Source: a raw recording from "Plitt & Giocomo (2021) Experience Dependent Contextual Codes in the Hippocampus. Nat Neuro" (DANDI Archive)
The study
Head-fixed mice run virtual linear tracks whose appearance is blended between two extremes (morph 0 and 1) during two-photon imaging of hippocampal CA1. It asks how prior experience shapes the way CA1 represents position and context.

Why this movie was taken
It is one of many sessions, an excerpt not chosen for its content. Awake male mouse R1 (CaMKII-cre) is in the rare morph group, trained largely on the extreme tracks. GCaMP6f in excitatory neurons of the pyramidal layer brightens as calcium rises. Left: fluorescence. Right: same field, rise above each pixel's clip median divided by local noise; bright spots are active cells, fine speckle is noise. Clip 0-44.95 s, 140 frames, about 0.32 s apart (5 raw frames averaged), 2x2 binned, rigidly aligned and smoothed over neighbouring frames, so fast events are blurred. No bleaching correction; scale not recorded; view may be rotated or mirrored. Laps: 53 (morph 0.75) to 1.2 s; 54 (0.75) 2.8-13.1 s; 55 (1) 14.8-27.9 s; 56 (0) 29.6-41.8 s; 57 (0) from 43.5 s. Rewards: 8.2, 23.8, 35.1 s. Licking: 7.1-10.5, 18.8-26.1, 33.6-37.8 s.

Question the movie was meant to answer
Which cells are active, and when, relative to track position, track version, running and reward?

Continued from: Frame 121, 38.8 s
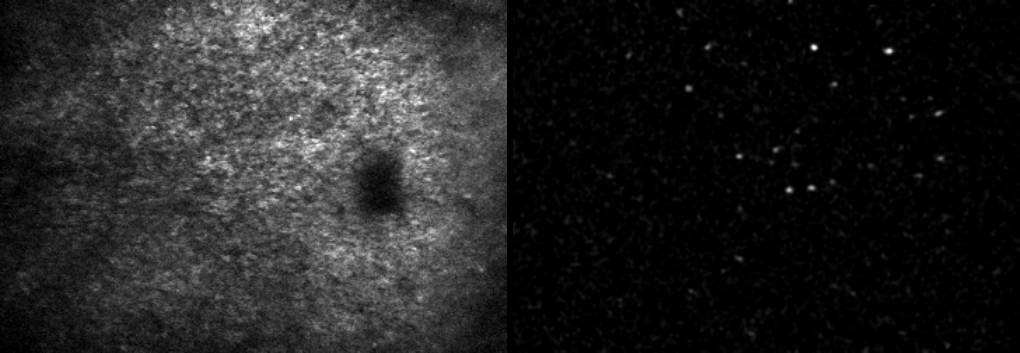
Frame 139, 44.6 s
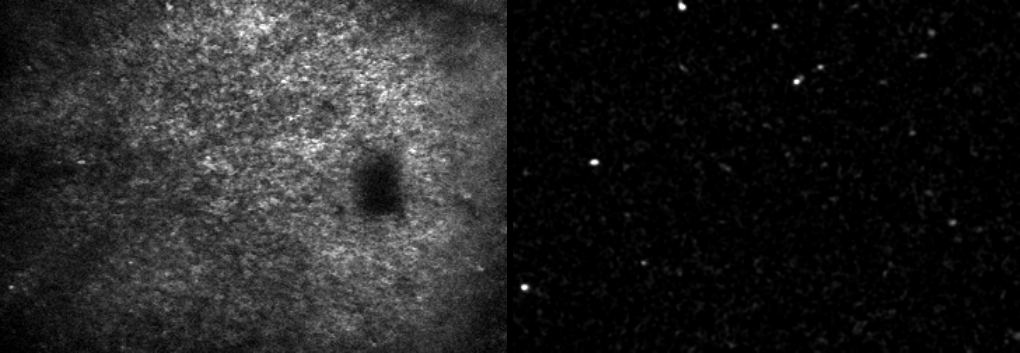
CA1 drives a broad late-track set, then repeats transition cells and early cells of the previous lap as lap 56 closes and lap 57 (also morph 0) begins. By 39.8 s about eight cells are strong, several of them also in raw fluorescence. At least two hold to 40.7 s while others join across the field, and one is still bright at 41.7 s, probably from continued or repeated firing. Licking stopped two seconds earlier and the mouse is running again from about 360 cm, so late-track place fields fit best. Another cell stays bright from 41.7 to 42.7 s, past the lap's end at 41.8 s, so the track scene alone does not sustain it.

The gap begins with mostly new cells, but its last part resembles earlier gaps: a far-side cell active before lap 56 returns at 42.4-43.3 s. At 43.7 s, just after lap onset, an irregular source at the field's edge dominates, in the same place as at 30.1 s, just after lap 56 began; it is gone by 44.6 s.

The early cells repeat too. A cell strong at 30.7 s fires at 44.0 s, and by 44.6 s most leading cells are ones that fired early in lap 56. The first cell of laps 54 and 55, silent at lap 56's onset, also reappears at 44.0 s, so the start of the track is not coded by wholly separate sets.

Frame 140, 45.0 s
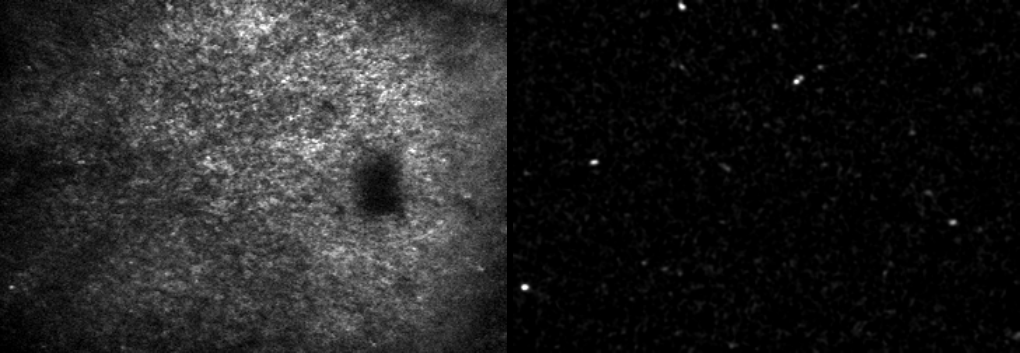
CA1 keeps the same few cells active 1.5 s into lap 57 (morph 0), with no strong new recruit. The compact leaders hold their places and most of their brightness, including one far from the gap that is still distinct in raw fluorescence. Another far cell and the one at the field's edge dim slightly, and several weak sources fade, while a cell just beyond the gap brightens. That cell led lap 56 at 31.7-32.3 s, beyond about 135 cm, and begins to rise here at nearly 120 cm, so it may be entering the same field.

Over 0.3 s, slow GCaMP6f decay and the frame smoothing could account for the others' persistence, so continued firing is possible but not required. There is no licking or reward here, so early place fields or running remain the likelier drivers.

The clip ends before these cells hand over. All the leaders also fired early in lap 56, and two of the far cells fired early in laps 54 and 55 as well. The start of the track thus has cells shared across morphs beside cells seen only in the morph 0 laps. More laps would be needed to settle how much of that difference is context.

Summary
CA1 pyramidal cells probably integrate entorhinal and CA3 input and fire in restricted parts of a track; GCaMP6f reports their calcium with a lag. Small sets of cells replaced one another, usually within about a second, and many of the same cells returned in the same order on later laps.

Laps 54 (morph 0.75) and 55 (morph 1) opened with the same two cells (3.2-3.9 and 14.9-15.8 s) and shared one sequence up to about 300 cm (8.7 and 20.4 s). The match then stopped, and lap 55 built a new longer-lasting set by 23.3 s. Lap 56 (morph 0) kept a few early cells but otherwise recruited a different, broader population (30.7-32.3 s). Lap 57 (morph 0) began to repeat lap 56 (44.0-45.0 s). Between laps, another sequence recurred. Activity fell after each reward while the mouse stood almost still, then revived.

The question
Largely, for these few laps. Position: before 300 cm, 20 of 32 strong lap 55 cells fired within 40 cm of the same place in lap 54, against 2-4 expected at shifted positions; time since lap onset remains an alternative because the paces were similar. Track version: population correlation before 300 cm was 0.57 between morphs 0.75 and 1, but 0.06-0.08 with morph 0; laps 56 and 57 matched at 0.57 over their shared first 120 cm. Context is the likely reason, not proven: in another session of this mouse two morph 0 laps run at different speeds did not match. Reward: two cells peaked near 296 cm at 8.1 s, at reward, and at 20.0 s, almost four seconds before it, so they do not follow reward delivery. No reward response repeated. Running: the lulls at 10.0, 24.6 and 36.5 s fell in or just after near-standstills.

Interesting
1. CA1 treats the 0.75 blend much like extreme 1, using the same sequence, while morph 0 calls up mostly other cells. This fits a network that settles into a familiar map after training on extremes. The pattern is clear, the cause moderate: task engagement can also reorganise CA1 maps [PMC9076532]. Test: interleave many laps of every morph, matched for speed and licking.

2. Cells also repeat a sequence between laps, with no track: the first two gaps correlate 0.69, the third 0.41-0.47 with them, and the fourth less, mostly at its end. They may code elapsed time, distance or the transition. Recurrence is near certain, meaning is not. Test: vary gap duration and running.

3. Beyond 300 cm laps 54 and 55 shared only 1 of 17 strong lap 54 cells, although reward had moved from 298 to 371 cm. Reward may reset the later sequence, or late fields may vary more. Confidence is low. Test: align many laps to both track and reward position, including omitted rewards.

